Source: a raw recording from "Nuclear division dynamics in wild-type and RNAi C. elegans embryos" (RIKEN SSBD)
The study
A collection of 3D time-lapse recordings of early C. elegans embryos, either wild type or with one gene silenced by RNAi, made to measure nuclear division dynamics.

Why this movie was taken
It is one recording of many, not selected for what it shows, and may be uneventful. In this embryo K06H7.1 was targeted by RNAi; the record does not give the gene's function or the knockdown efficiency. Imaging is label-free DIC, so no marker or colour reports a molecule. The six panels are six focal planes of the same embryo, 3.5 µm apart, in reading order; a nucleus can pass from one panel to the next. Scale 0.158 µm per pixel. There are 180 frames, 40 s apart, nominally 0 to 119.3 min; time since fertilisation is not recorded and anterior is not marked. Each frame was shrunk and divided by its median brightness, so overall brightness changes over time are not meaningful. 28 frames are missing and black; these are gaps in the copy. The frame order has not been independently checked, so continuity between frames should be verified. Wild-type recordings exist in the collection, but none is shown alongside.

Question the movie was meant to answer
How do nuclear positions and the timing of nuclear and cell divisions behave in an embryo after RNAi of K06H7.1?

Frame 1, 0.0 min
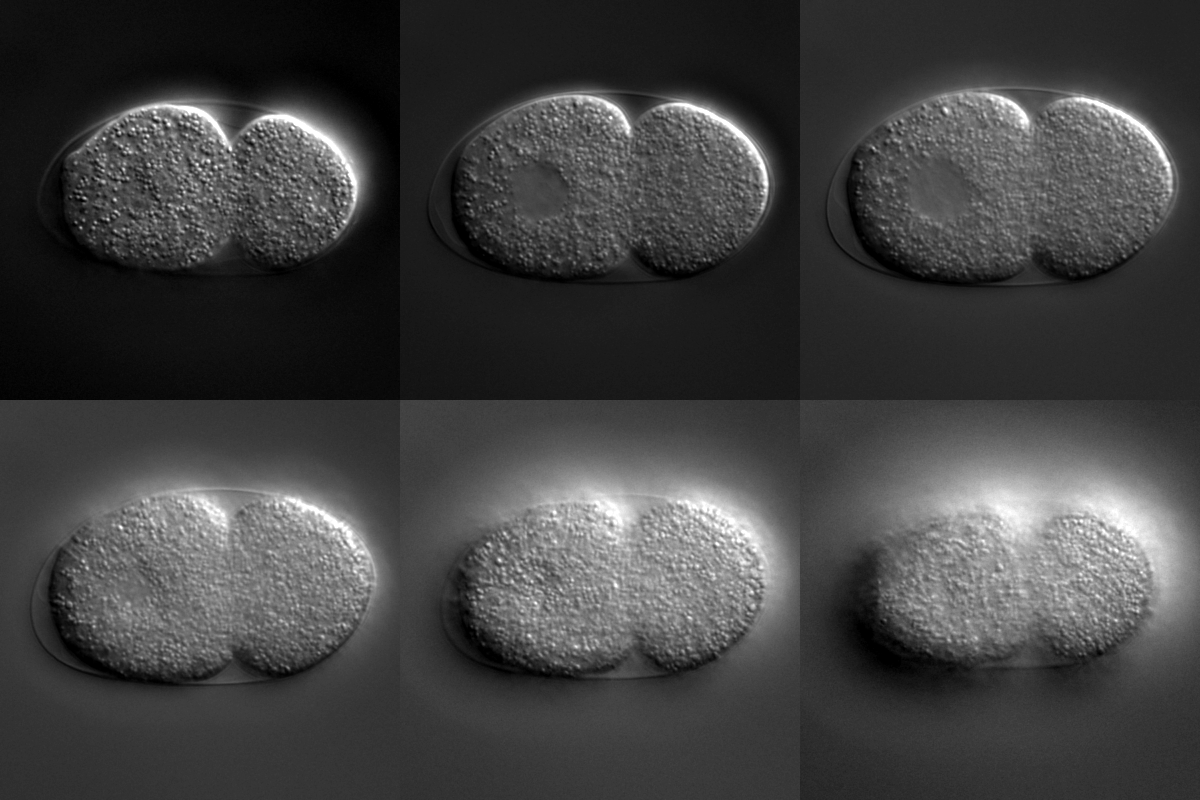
This *C. elegans* embryo is most likely a single zygote near full pseudocleavage, not a two-cell embryo, running on maternally supplied proteins inside a rigid eggshell. In wild type, the sperm centrosomes trigger actomyosin to flow anteriorly while PAR domains separate, and the edge of that contractile domain cuts a deep but temporary furrow. Wild-type recordings of the same collection show such a furrow while the two pronuclei still lie in opposite halves, before any division. Silencing K06H7.1 asks whether nuclear positioning or division timing depends on that gene; its function is not given, and the knockdown may be partial.

Deep clefts pinch this embryo about 60% of the way from the end with the wider gap beneath the eggshell. The larger lobe, probably anterior, holds one broad, smooth-edged clearing in the upper-middle planes, set well away from the furrow. It excludes yolk granules and is probably the maternal pronucleus; an AB nucleus is the alternative. The smaller lobe shows no comparable nucleus, which fits a paternal pronucleus still close to the posterior cortex. No continuous membrane between the lobes is resolved, but one frame cannot prove that the cytoplasm is shared.

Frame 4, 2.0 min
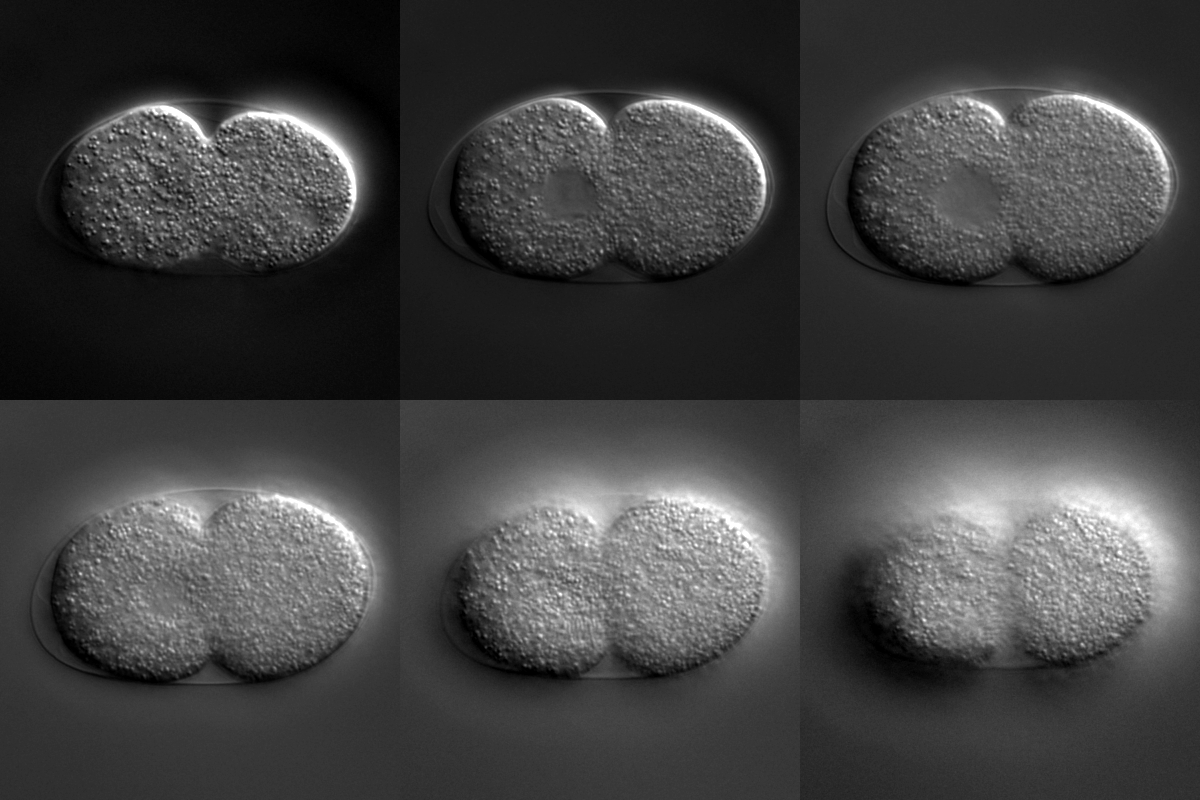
The zygote moves its pseudocleavage furrow toward the presumptive anterior across the focal planes, so one lobe shrinks as the other enlarges. That is hard to reconcile with two sealed cells, and granular cytoplasm appears continuous between the lobes.

In wild type, the anterior actomyosin flow carries the edge of the contractile domain forward while PAR domains separate. The same process probably drives the furrow's shift here, though no cortical marker shows it.

The large granule-free clearing behaves as expected of the maternal pronucleus. It moves steadily toward the furrow by about a tenth of the embryo's length, probably carried by the returning cytoplasmic flow or pulled by dynein along sperm-aster microtubules. A small clearing appears beside the opposite pole, clearest at 0.7 min, and is probably the paternal pronucleus; its position supports that end being posterior. Furrow relaxation and pronuclear meeting would confirm this reading.

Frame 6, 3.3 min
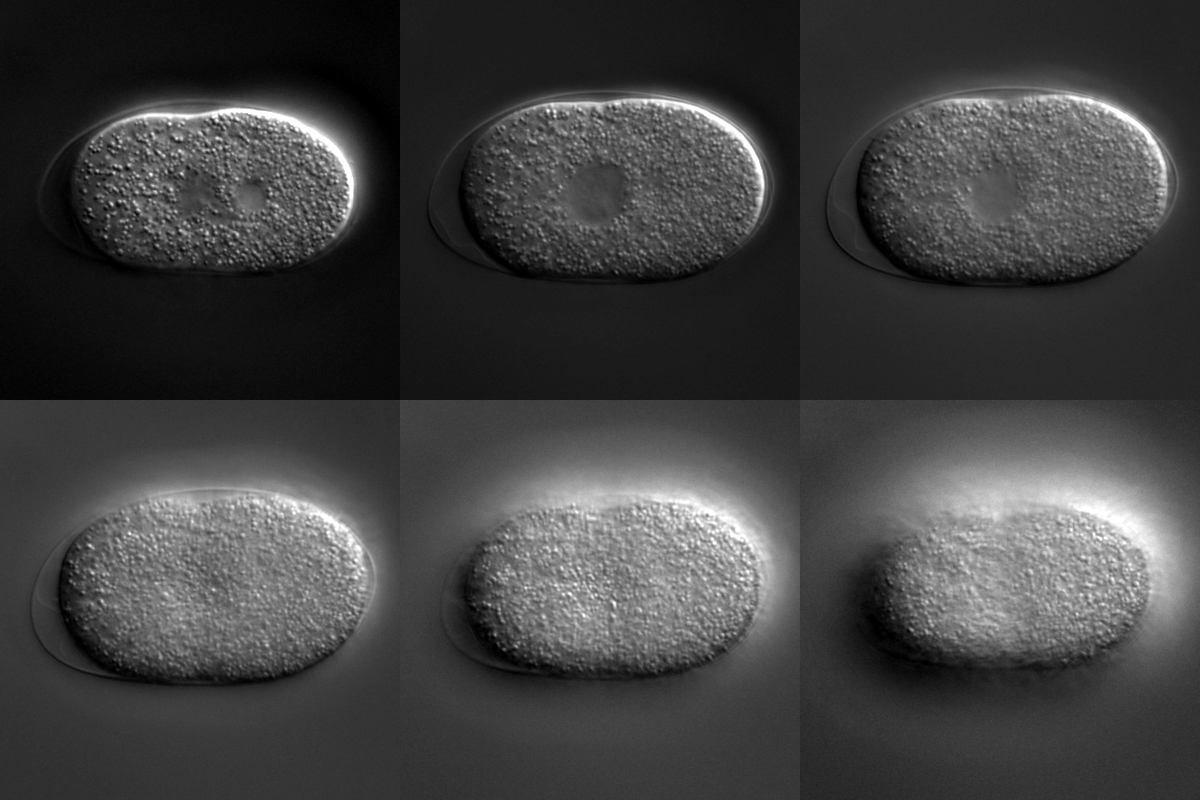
The embryo is confirmed as a single zygote: the pseudocleavage furrow relaxes without sealing two cells. The clefts shallow by 2.7 min and are almost gone at 3.3 min, leaving one continuous granular cytoplasm. Cortical contractility is probably falling as the anterior actomyosin flow ends, as known from wild type.

Meanwhile the two pronuclei converge. The maternal pronucleus advances by about another tenth of the embryo's length, to just anterior of the middle. The paternal pronucleus, now a distinct clearing about 5 µm across in the uppermost plane, moves inward from near the presumptive posterior pole by about a fifth of the length, mostly by 2.7 min. Its centrosomes probably nucleate the microtubules along which dynein hauls the maternal pronucleus, while forces on the same asters centre the paternal one.

They are now close, but they lie at different depths, so contact is unproven. The paternal pronucleus is about half as wide as the maternal one, perhaps because the uppermost plane cuts it off-centre. In wild-type recordings of this collection the pronuclei meet in the posterior half, about 64% along the embryo in the one measured. This approach is more central, although one embryo cannot tie the difference to K06H7.1 RNAi.

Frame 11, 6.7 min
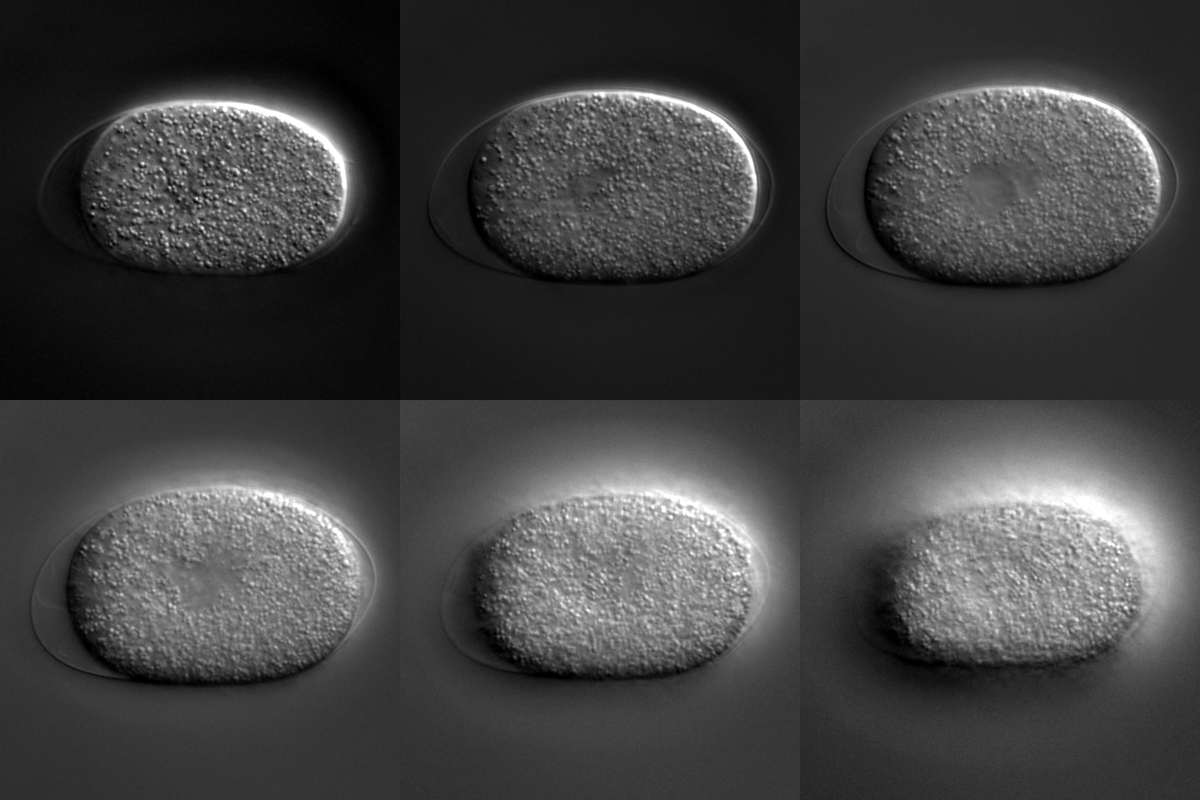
The zygote brings its pronuclei together and probably enters its first mitosis. The paternal pronucleus closes on the maternal one by 4.0 min, and by 4.7 min it abuts it in one plane, close to mid-length. The paternal pronucleus is seen there only in that plane, as a wedge 4-5 µm wide beside a maternal pronucleus of about 9 µm, so it is probably small rather than cut off-centre. In a wild-type recording the two are about equal at meeting. Poor paternal growth or chromatin decondensation could explain this, but no chromatin is visible. The pair then sinks toward mid-depth while staying near mid-length.

From 5.3 min the maternal pronucleus loses its smooth, round outline. By 6.7 min an irregular granule-free zone spans the middle planes, with no distinct nucleus. Nuclear envelope breakdown and early spindle assembly would explain this, with microtubules excluding yolk granules; sinking alone could not leave every plane without a crisp nucleus. Spindle poles and orientation remain unresolved.

The pseudocleavage furrow is gone by 4.7 min, and the zygote draws back from the anterior eggshell, opening a gap there as wild type also does when this furrow relaxes. Meeting and apparent breakdown are about two minutes apart, against about four in the wild-type recording, so the paternal pronucleus has had little time to grow.

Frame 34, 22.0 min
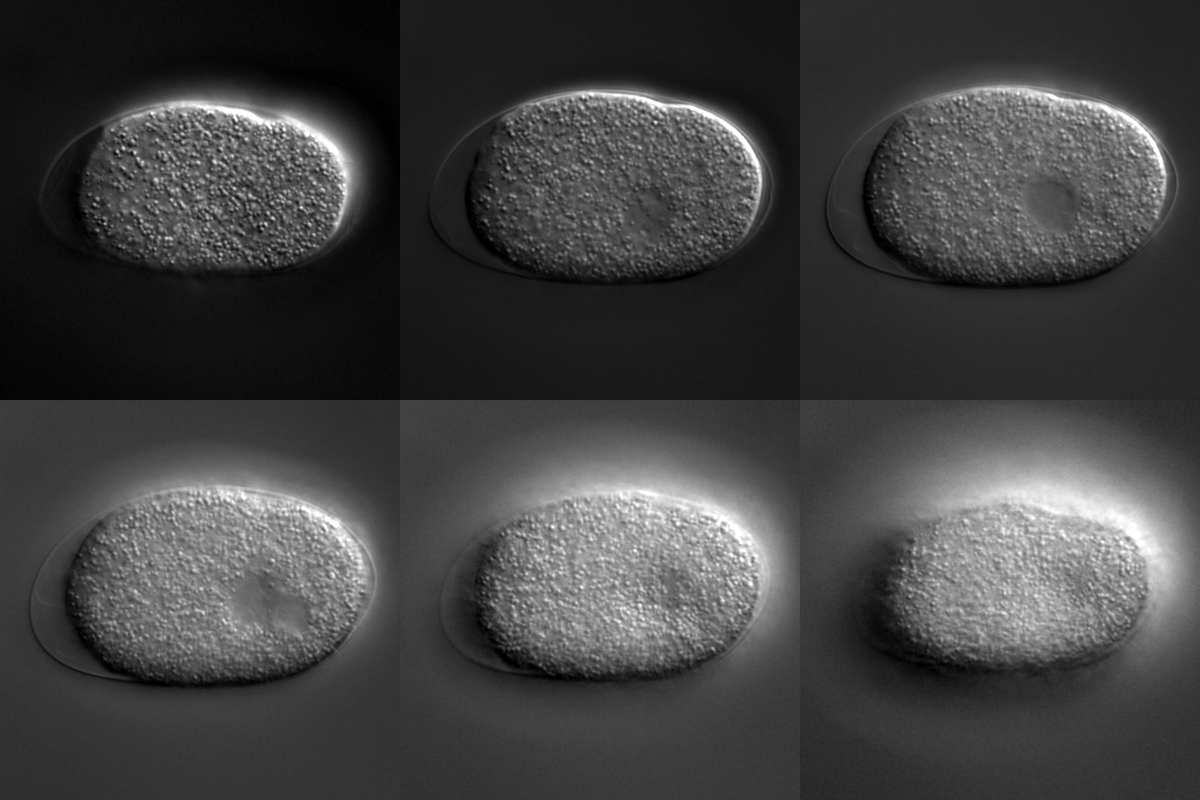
The embryo leaves a prolonged first mitosis without dividing, and nuclei re-form close together in one undivided cytoplasm. The granule-free zone lengthens along the long axis by 10.7-12.0 min and slants in depth, with its anterior part in the upper planes and its posterior part deeper, so it is probably a tilted spindle. It never develops the two rounded polar clearings that spread apart within about three minutes of breakdown in a wild-type recording. The zone then shifts toward the presumptive posterior. A nucleus with a smooth round outline is present there by 18.0 min, about 12 minutes after apparent breakdown, roughly twice the 6-7 minutes in that wild type. At 22.0 min it is large and sharp, about 60-65% along the embryo, with a smaller, irregular clearing beside and beneath it that could be a second nucleus. Neither lies anteriorly.

Sister chromosomes probably failed to move far apart along a weak or short spindle; chromatin is not visible. The delay would fit the spindle checkpoint, which slows mitotic exit in nematode embryos when kinetochores are unattached [PMC7290841]. The posterior shift suggests asymmetric cortical pulling still acts.

Shallow, one-sided cortical indentations appear from 16.7 min, but no boundary crosses the cell. Wild-type zygotes start furrowing about four minutes after breakdown [PMC11022077], so this is late and ineffective, consistent with an RNAi effect but not proof of one.

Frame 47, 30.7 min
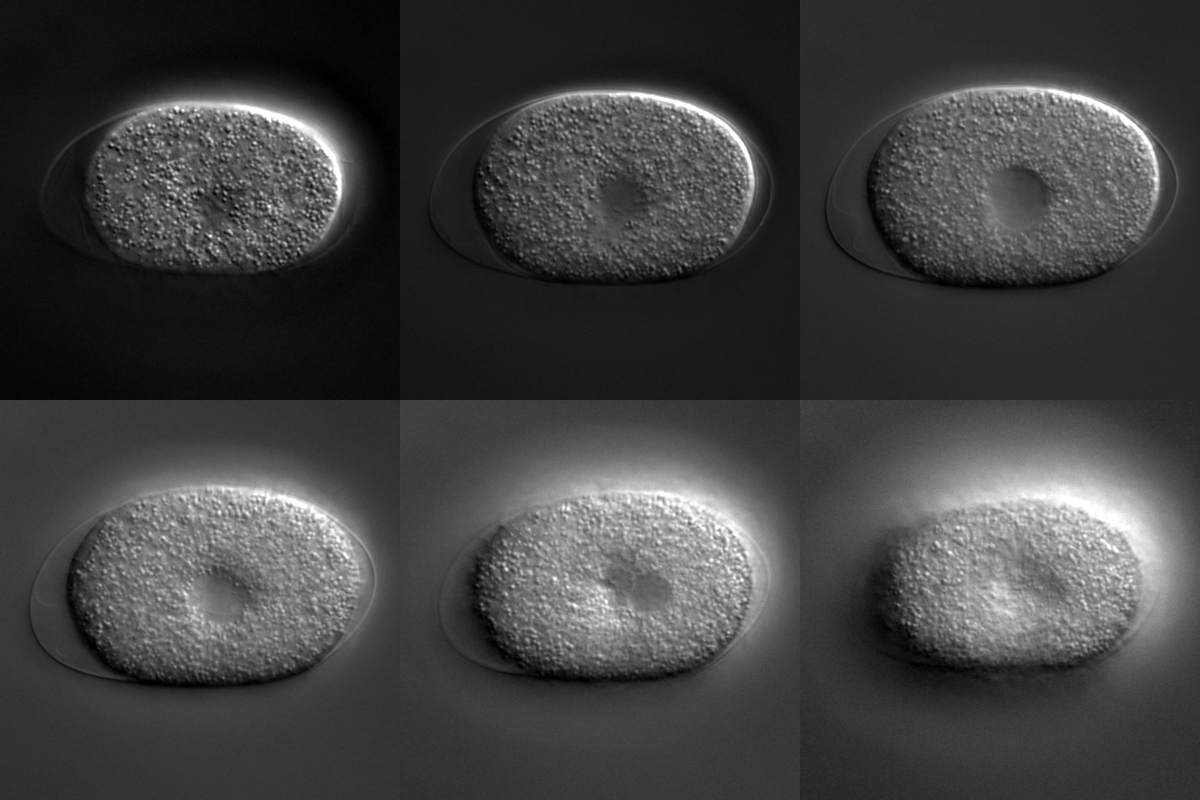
The embryo has entered a second cell cycle without cytokinesis, with at least two nuclei in one cytoplasm. The irregular clearing beneath the large nucleus becomes two lobes by 23.3 min, and by 28.0 min a smaller, round nucleus is distinct one or two planes deeper and more posterior. They could be sisters from the ends of a short, tilted spindle, maternal and paternal sets enclosed separately, or missegregated chromosomes; chromatin is not visible.

Both nuclei hold posteriorly until 28.0 min, then move together toward mid-embryo by about 13% of its length in under three minutes. The large one, now somewhat bigger, reaches the centre. Dynein pulling on asters probably moves them as a linked group, as it centres wild-type pronuclei before mitosis. Granule-free areas beside the nuclei may be centrosomal.

The cortical indentations smooth out by about 24.7 min, and from 28.0 min the zygote also draws back from the posterior eggshell, perhaps as cortical tension becomes more even. Both nuclei remain distinct, so breakdown has not visibly begun.

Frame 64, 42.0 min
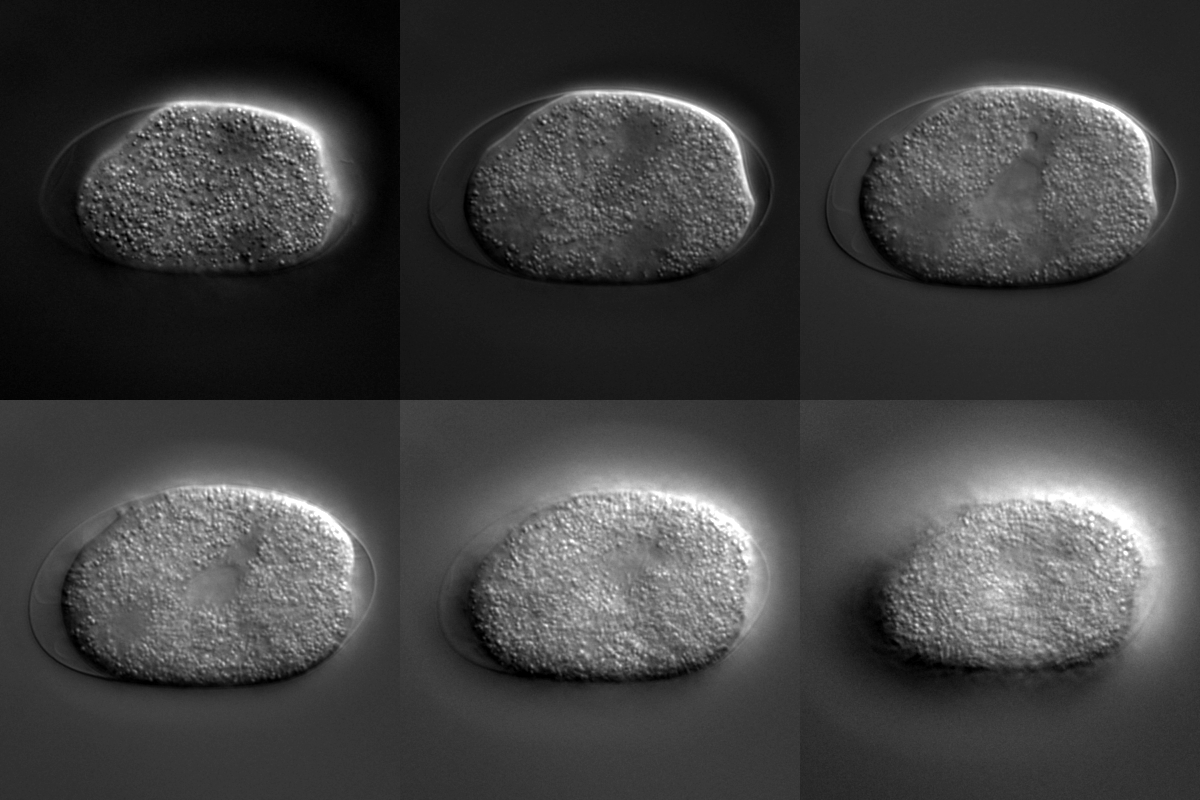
The undivided embryo has entered its second mitosis, probably on a multipolar spindle. The large nucleus stays near the centre and distinct until 38.0 min, with granule-poor zones spreading from it along the long axis in the upper planes by then; these are probably growing centrosomal asters. The smaller, deeper nucleus becomes hard to distinguish by 34.7 min, perhaps hidden by neighbouring clearings. The large nucleus looks smaller and less crisp at 40.0 min, and by 42.0 min an irregular, branched clearing replaces it, consistent with envelope breakdown.

Several separate clearings now surround that central zone, toward the anterior and on both flanks posteriorly. Centrosomes retained after the failed division would normally have duplicated to four, which could explain them, although poles and chromosomes are not visible.

The cortex deforms too, flattening on one anterior flank and denting inward at the posterior end. Aster pulling or actomyosin contraction could cause this; no furrow crosses the embryo. Roughly 34 minutes separate the two apparent breakdowns, about twice the 15-16 minutes between zygote and AB breakdown in wild-type recordings of this collection. Both a longer first mitosis and a longer interphase, about 22 minutes, contribute; temperature is not recorded.

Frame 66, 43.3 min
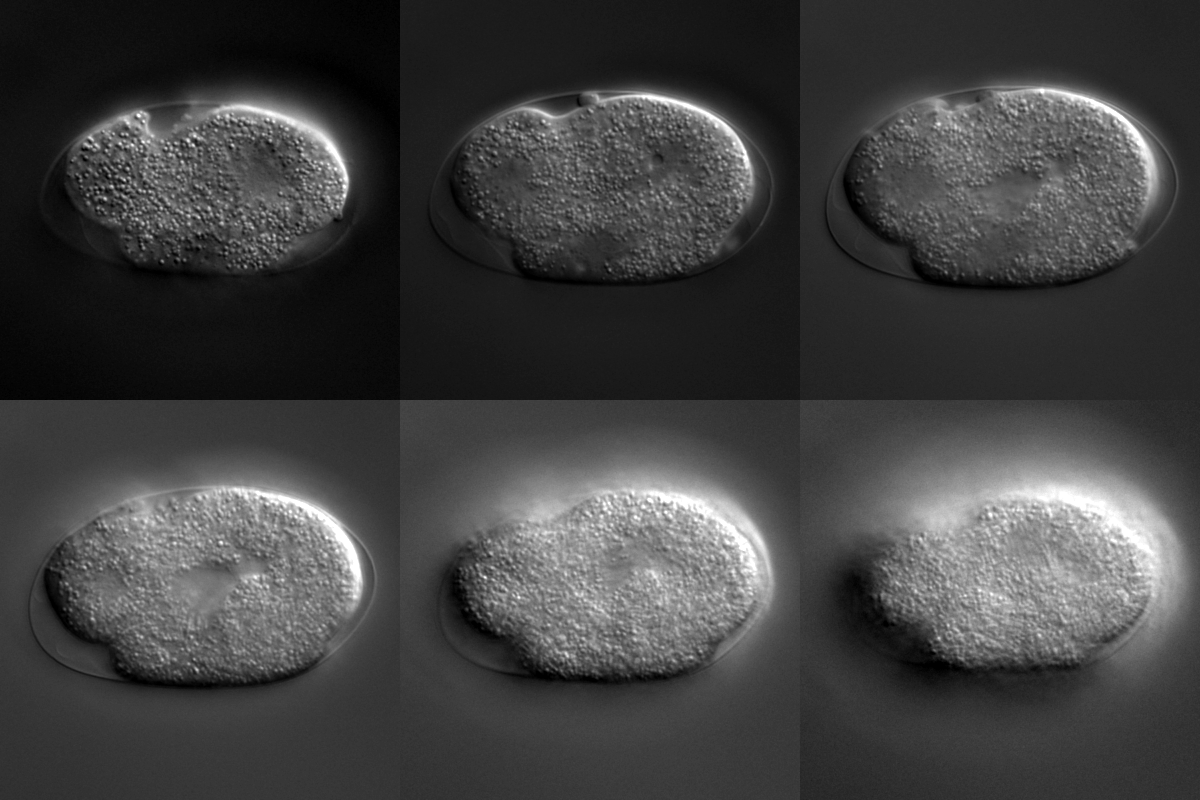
The embryo is probably leaving its second mitosis, with contractility rising at the cortex and the first hints of cytokinesis. A notch cuts into one anterior flank at 42.7 min and deepens by 43.3 min, when a second, sharper indentation appears on the opposite flank, slightly more anterior. Both lie roughly between the anterior clearing and the central spindle region, where microtubules from neighbouring asters could focus RhoA and actomyosin. Granular cytoplasm still runs continuously between them, so nothing has been cut. Earlier indentations that smoothed out warn that these may too.

Meanwhile the posterior dent springs back and the anterior end pushes into its gap, lengthening the embryo by nearly a tenth. Squeezing of cytoplasm out of the contracting flanks would explain this; spindle elongation could contribute. The central clearing swings from oblique toward the long axis, and the anterior clearing moves outward, consistent with anaphase-like aster pulling. Chromosomes remain invisible, so segregation is unproven.

